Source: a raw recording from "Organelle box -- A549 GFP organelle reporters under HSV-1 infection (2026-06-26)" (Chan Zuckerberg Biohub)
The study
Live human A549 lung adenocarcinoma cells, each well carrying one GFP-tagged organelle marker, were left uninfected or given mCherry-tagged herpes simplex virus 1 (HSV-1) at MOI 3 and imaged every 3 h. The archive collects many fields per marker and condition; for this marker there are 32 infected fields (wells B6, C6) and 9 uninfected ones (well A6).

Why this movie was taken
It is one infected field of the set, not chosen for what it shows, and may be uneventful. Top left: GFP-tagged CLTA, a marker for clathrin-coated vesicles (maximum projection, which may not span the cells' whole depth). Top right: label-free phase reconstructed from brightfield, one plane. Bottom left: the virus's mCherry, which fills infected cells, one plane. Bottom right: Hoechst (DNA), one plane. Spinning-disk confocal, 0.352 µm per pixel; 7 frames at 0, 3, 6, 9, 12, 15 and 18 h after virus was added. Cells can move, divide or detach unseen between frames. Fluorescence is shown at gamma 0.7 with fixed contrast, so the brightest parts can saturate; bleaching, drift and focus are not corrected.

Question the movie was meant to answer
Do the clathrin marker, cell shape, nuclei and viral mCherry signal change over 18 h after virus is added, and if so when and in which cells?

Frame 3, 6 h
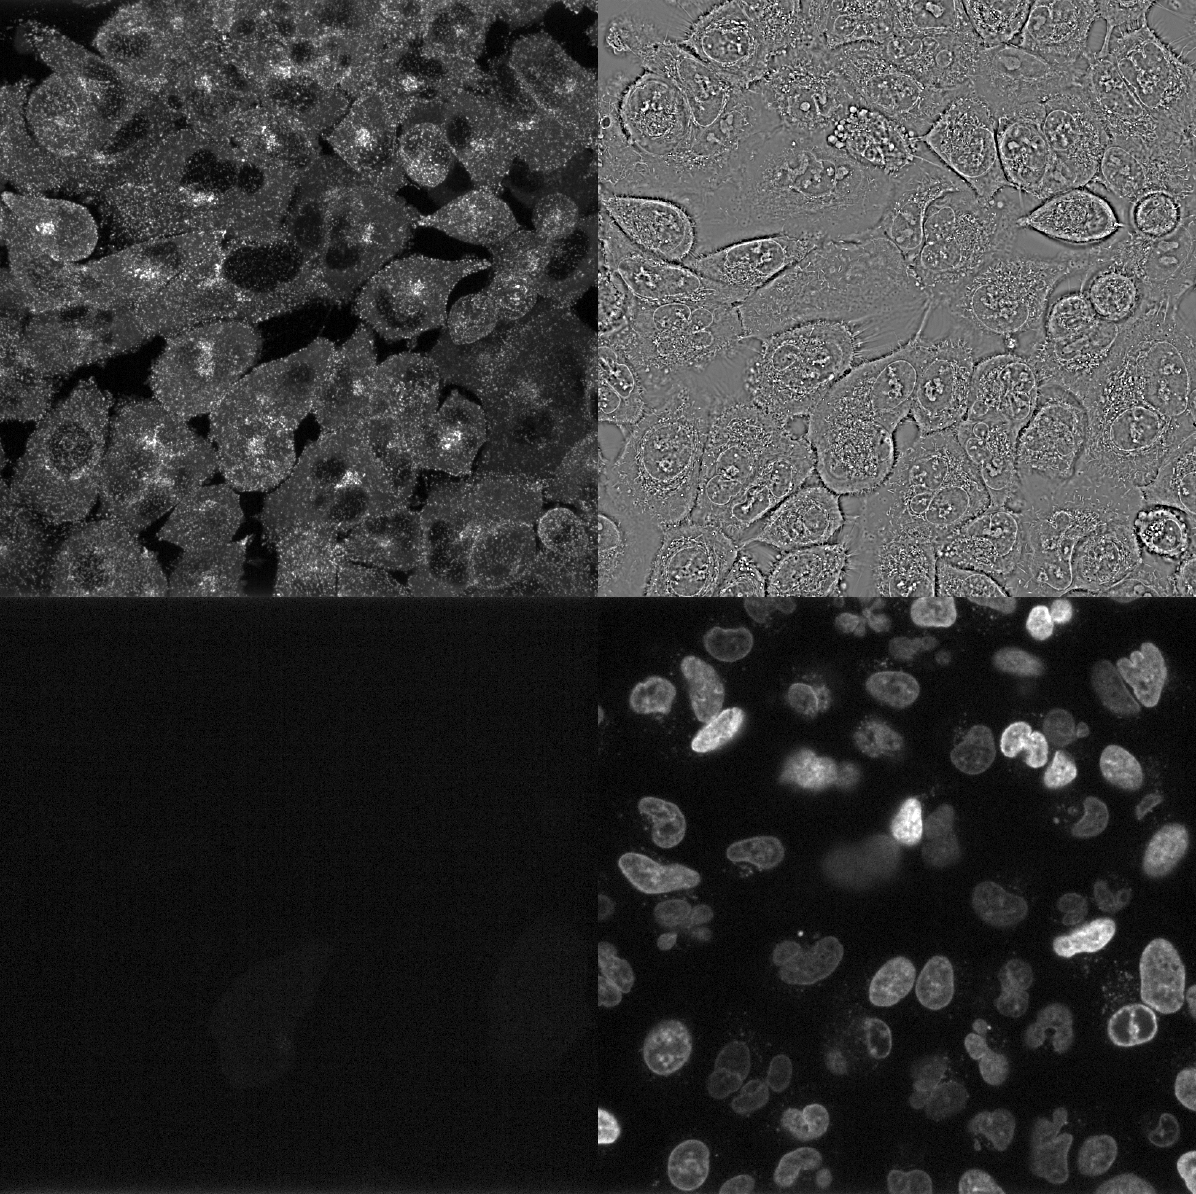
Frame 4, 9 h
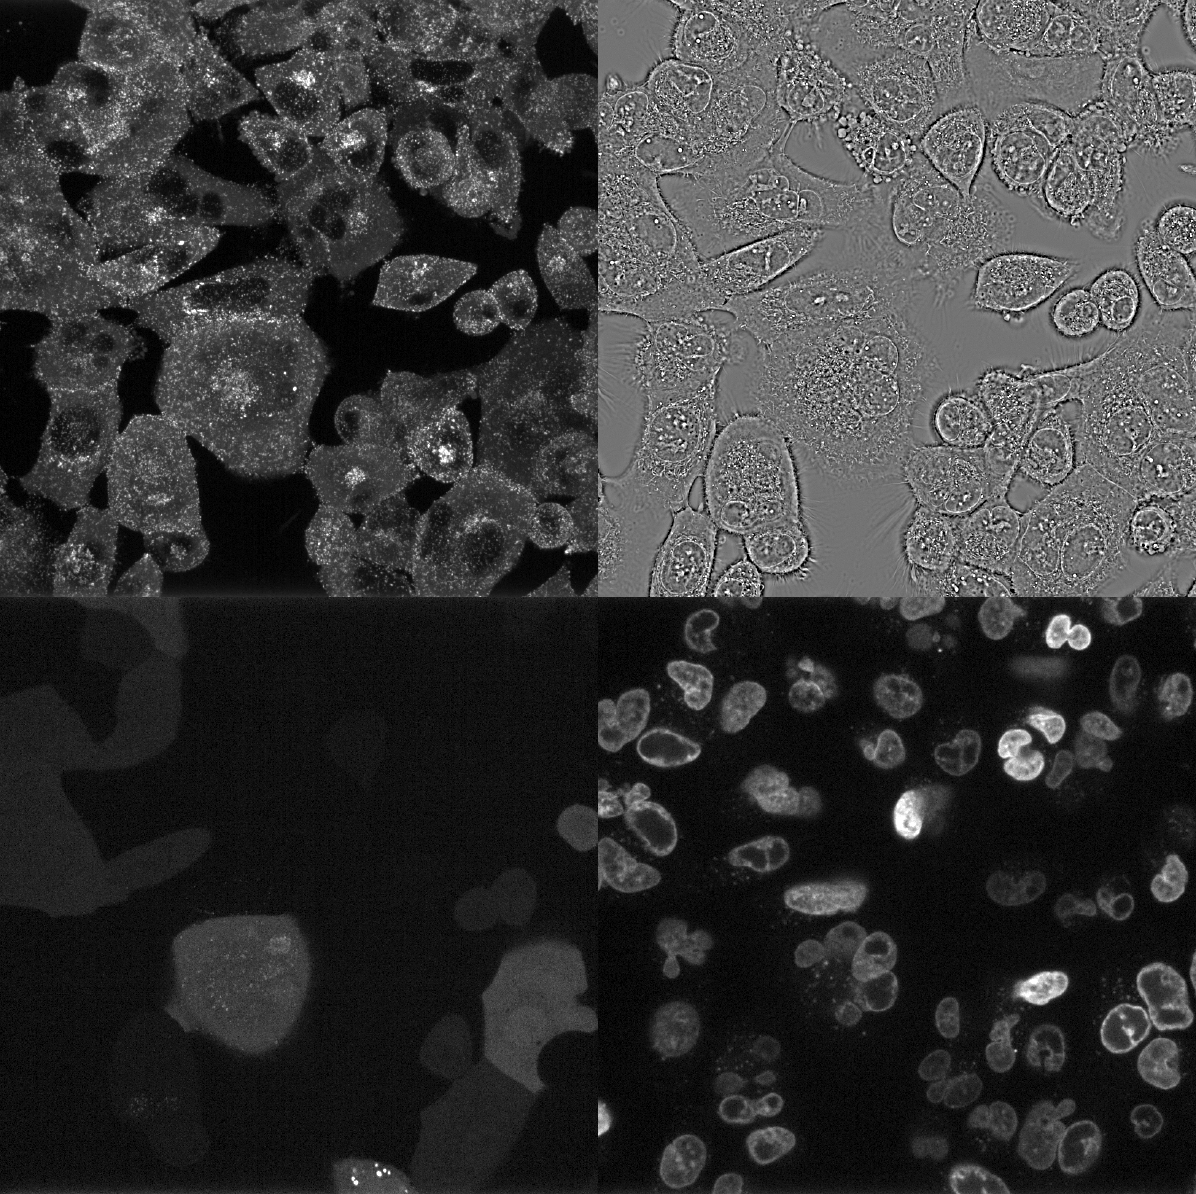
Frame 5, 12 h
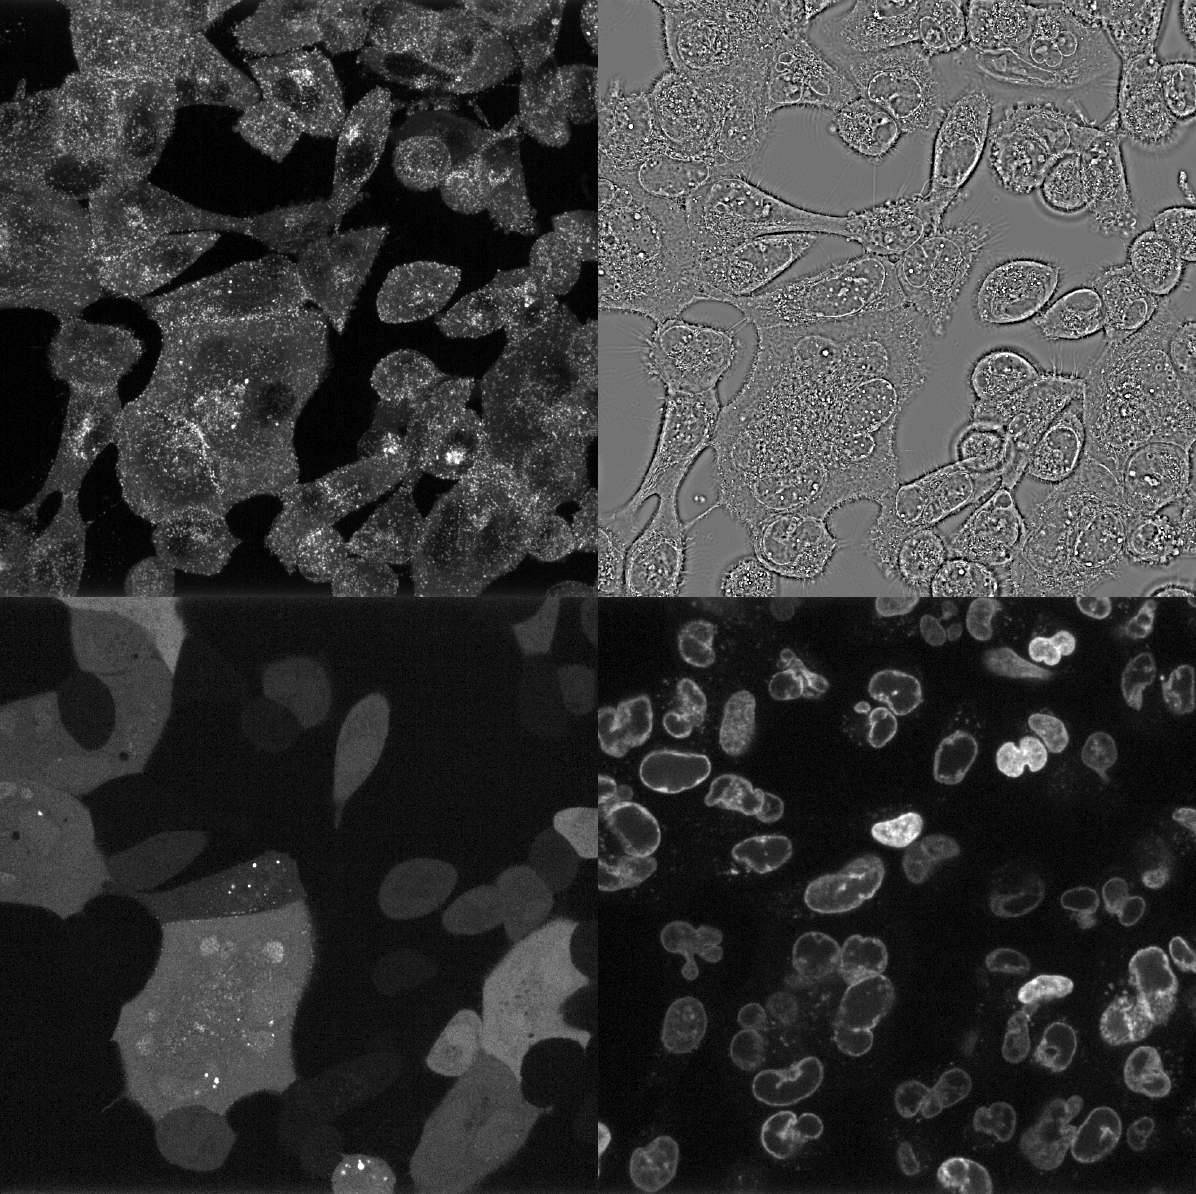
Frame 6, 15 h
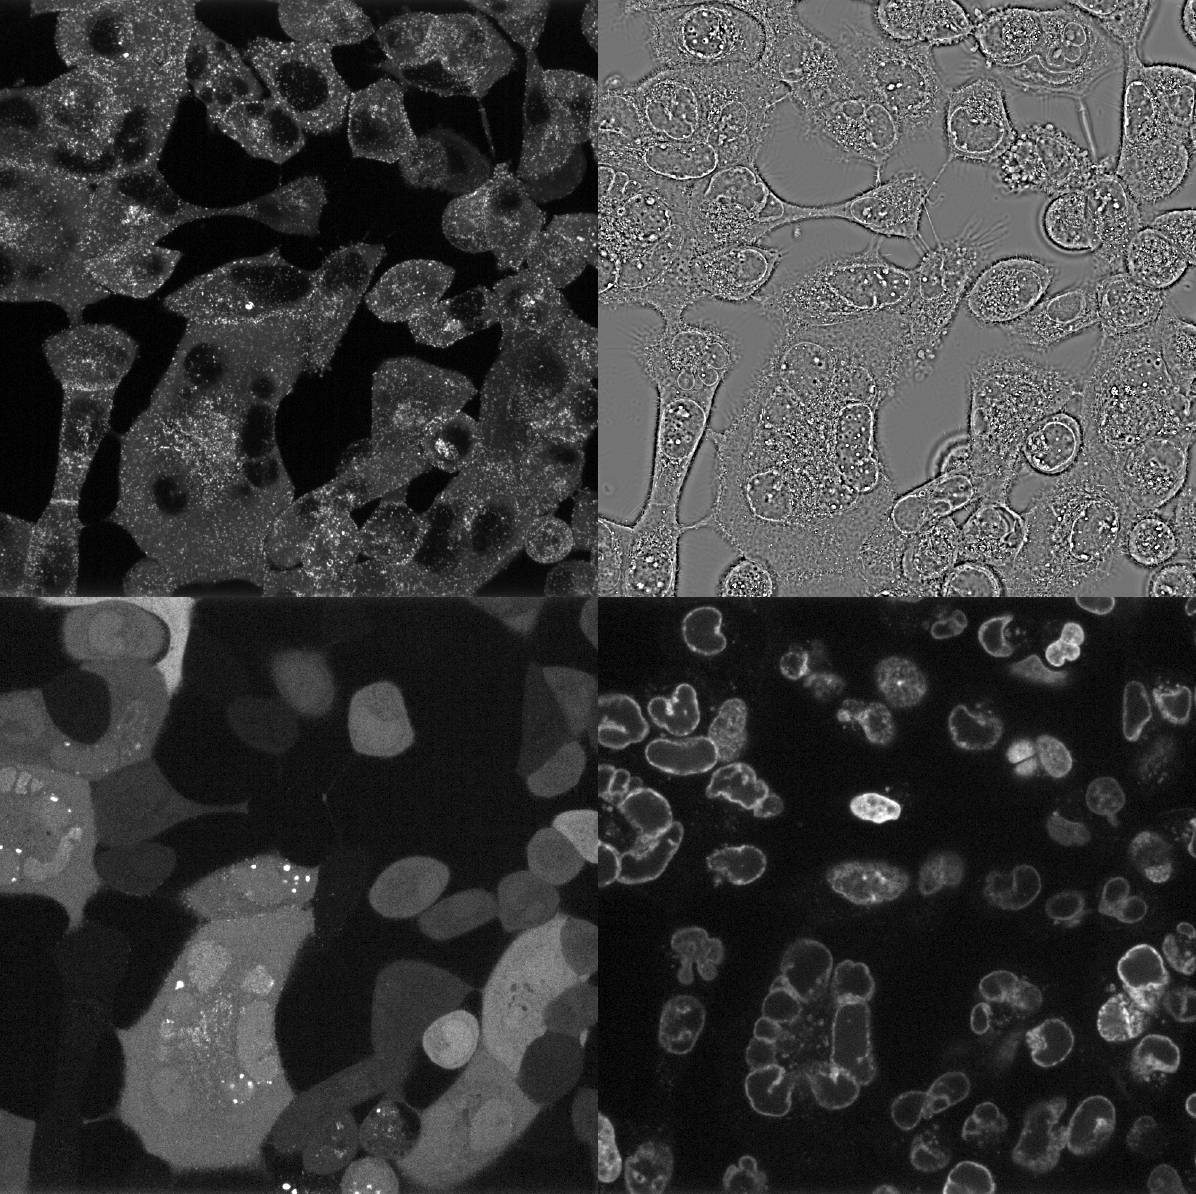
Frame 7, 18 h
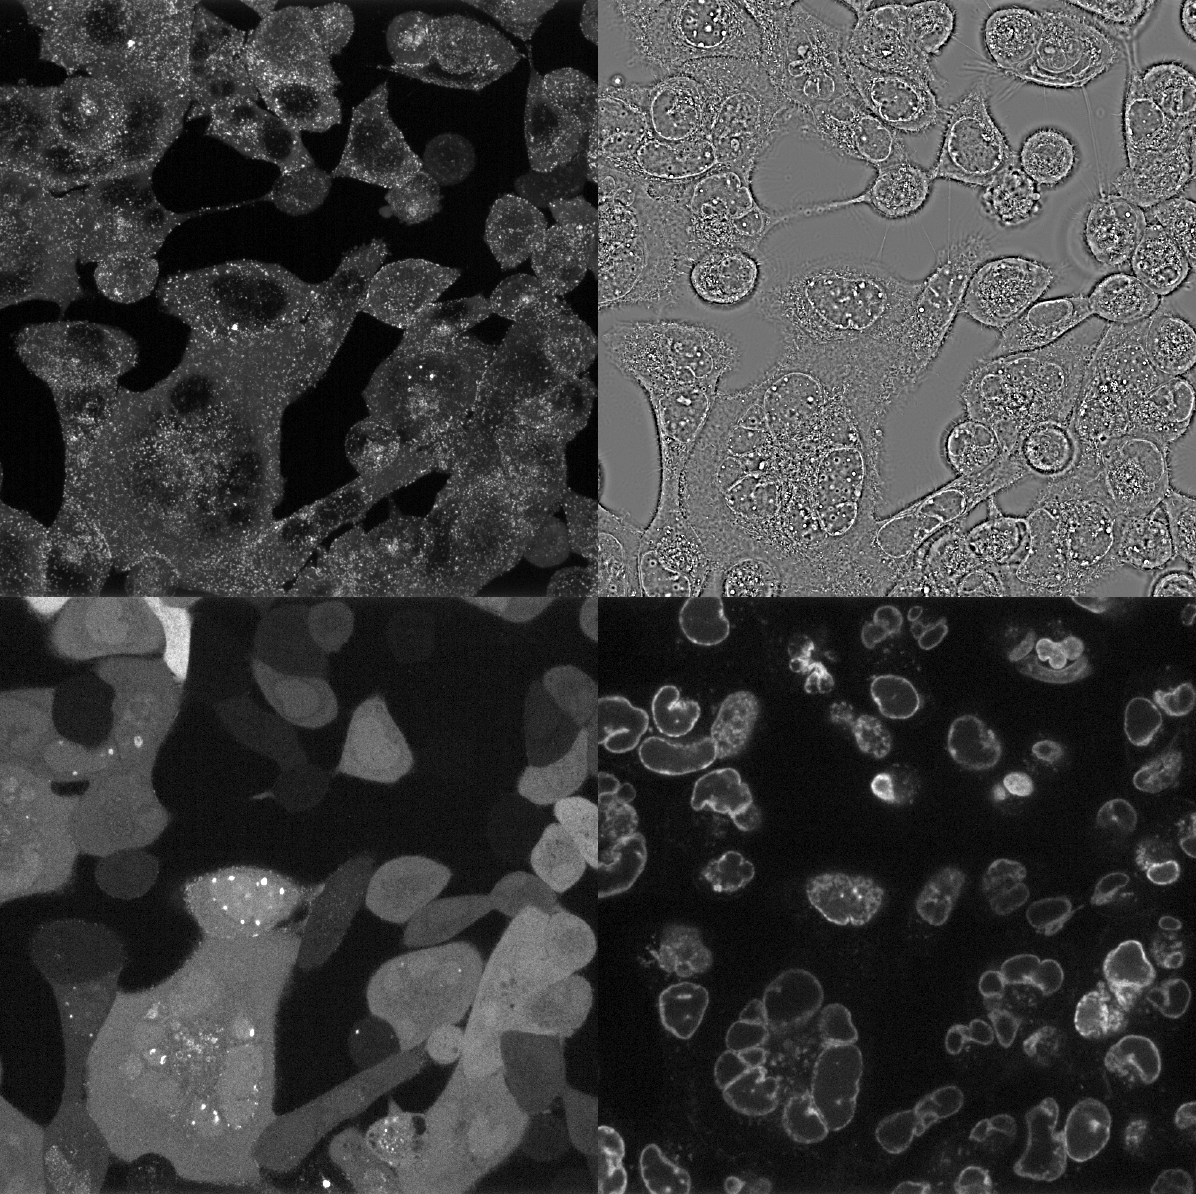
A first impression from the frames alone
The syncytium builds one shared centre: a loose CLTA field, mCherry granules and Hoechst specks inside a rosette of hollow nuclei. Seen: from 9 h the broad cell has one wide, loose CLTA field instead of separate compact clusters. By 15 h about ten mostly hollow nuclei surround it, and mCherry granules and small extranuclear Hoechst specks lie in the same centre; at 18 h the ring is about as wide. Known: in multinucleate cells, microtubules can gather nuclei and Golgi membranes, and HSV-1 takes its envelope from trans-Golgi or endosomal membranes. Inference: the pooled compartment could be a common assembly site, a degradative hub, or just leftover organelles displaced by the nuclei. The Hoechst specks also occur near nuclei at 0 h and in uninfected cells, so they are not viral DNA by default.

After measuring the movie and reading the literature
Fused herpes-infected cell shares one ringed centre
In one fused herpes-infected cell, clathrin-marked vesicles, viral-reporter granules and small DNA-dye specks gathered in the same middle zone inside a ring of swollen nuclei; a cell in another well repeated the clathrin and DNA-dye part, but not convincingly the reporter granules or the full ring.

What must be said first is what is missing: nothing here labels microtubules, centrosomes, trans-Golgi, lysosomes or virus particles, and no full z-stack is available. The mechanism and the identity of the shared centre are untested.

The pattern itself is real in one cell. At 15 and 18 h about ten hollow Hoechst profiles ring a central zone. With nuclei excluded, CLTA spots inside are 2.4-2.8 times as dense as in cytoplasm outside the ring, and mCherry granules and Hoechst specks are roughly eight to sixteen times as dense. A cruder placement test that did not exclude nuclei failed to show Hoechst enrichment and was weaker for CLTA at 18 h, so the result rests on masking. The three kinds of spots share a zone, not the same bodies.

The history needs correction. At 9 h there are two cells: mCherry is 0.132 in one and 0.029 in the other. By 12 h they read 0.215 and 0.212, while another neighbour remains at 0.104. They therefore mixed contents between those frames. Each had its own CLTA field, a CLTA-lined seam remained at 12 h, and the closed ring with one broad field appears only at 15 h. I did not track the fields merging.

A second fused cell, in another well, repeats the CLTA and Hoechst enrichment but only weakly the mCherry granules. By eye, about 3 of 9 cells with at least four nuclear profiles have a CLTA patch between nuclei, one has a closed ring with all three signals, and at least two have packed nuclei without a hub. The claim is therefore about one cell, with a partial repeat, not about HSV-1 syncytia in general.

Looseness is not special to the syncytium. In infected fields 41 of 194 other CLTA cluster detections are at least 133 square microns, compared with 0 of 100 in uninfected fields. Infection, not fusion, may loosen the marker. Uninfected cells also show perinuclear Hoechst specks and multilobed nuclei, so specks are not viral DNA by default and profiles are not a count of fused cells.

Ordinary pooling of juxtanuclear organelles after fusion is the best account, about 60%; passive packing alone is about 25%. A dedicated assembly site is about 5%: particles do meet trans-Golgi membranes near nuclei in PMC11406995, the nearest paper opened, but this mCherry fills cells. Maximum projection and a thicker centre could exaggerate CLTA enrichment; the other two channels are single planes, though cell thickness may still affect them.

The record has no paper. What remains new is a live, time-ordered example; older syncytium studies, recalled but unread, may already contain the principle.

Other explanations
1. Passive packing by swollen nuclei, alone: about 25%. For: nuclei swell as the ring closes, and packed-nuclei syncytia have no space and no hub. Against: wide outer cytoplasm with far fewer spots, and a CLTA field in each partner before the ring.
2. Dedicated common virus-assembly site: about 5%. For: HSV-1 particles associate with juxtanuclear trans-Golgi/Rab6 membranes (PMC11406995). Against: mCherry here is a cell filler, its granules do not coincide with CLTA (r -0.05 and -0.005), and they are weak or absent in the second cell.
3. Infection-wide CLTA dispersal with no syncytium-specific change: explains the looseness and size (41 of 194 other clusters at least as large), but not the enrichment within the ring.
4. Pre-existing multilobed cell: contributes to nuclear profiles (such cells occur uninfected); cannot alone explain mCherry equalisation.
5. Projection or masking: about 10% for the full three-signal claim. CLTA maximum projection could add vesicles above or below the plane, and thin outer cytoplasm could look sparser than a thick centre. mCherry and Hoechst are single planes, so they are not projection products, but centre thickness or focal height could favour them too.
6. Hoechst specks as viral DNA: not supported; similar specks in uninfected cells. mCherry-Hoechst correlation r 0.055 at 15 h and 0.162 at 18 h (largest shifted control 0.146), weak and inconsistent.

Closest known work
Nearest opened: PMC11406995 (by keyword). Same: HSV-1 proteins and capsids with trans-Golgi/Rab6 membranes beside the nucleus. Different: Vero cells at 6 h before cytopathic effect, no ring in passages read. Left as new: a time-ordered live CLTA view of one fusion followed by a ringed hub.
PMC2882321 (by keyword): ICP0 dismantles microtubules; cites Avitabile et al. 1995 on Golgi and microtubule redistribution in HSV-infected cells (cited paper not opened). This also cautions against assuming intact microtubules.
PMC8472861 (by keyword): henipavirus syncytia review; cites Lavi et al. 1996 on Golgi rearrangement in coronavirus syncytia (not opened).
PMC13556964 and PMC10535440 (by keyword): HSV-1 syncytium formation; no hub in passages read.
Recalled, not read or found: Ward et al. 1998 (Golgi in HSV-1 syn- polykaryocytes), Holmes and Choppin 1968 (microtubules and nuclei in viral syncytia). These may already contain the principle.

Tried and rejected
Pixel colocalisation of the three signals: essentially none.
CLTA peak map as a merging test: uninformative.
Patch size as evidence of pooling: rejected after adding infected cells as controls.
Unmasked placement test: reported although adverse; confounded by nuclear rims.
First 15 h mCherry comparison had a disc outside the cell; replaced in a check by 0.278, 0.265, 0.251.
First nuclear mask also filled area outside the cell; the outside comparison was remade with hand-drawn nuclear exclusion. Outlines were drawn unblinded.
CLTA density in the main hub falls slightly from 15 to 18 h (10.9 to 9.4), so there is no progressive build-up there.
The number of original cells in the ring was not determined.

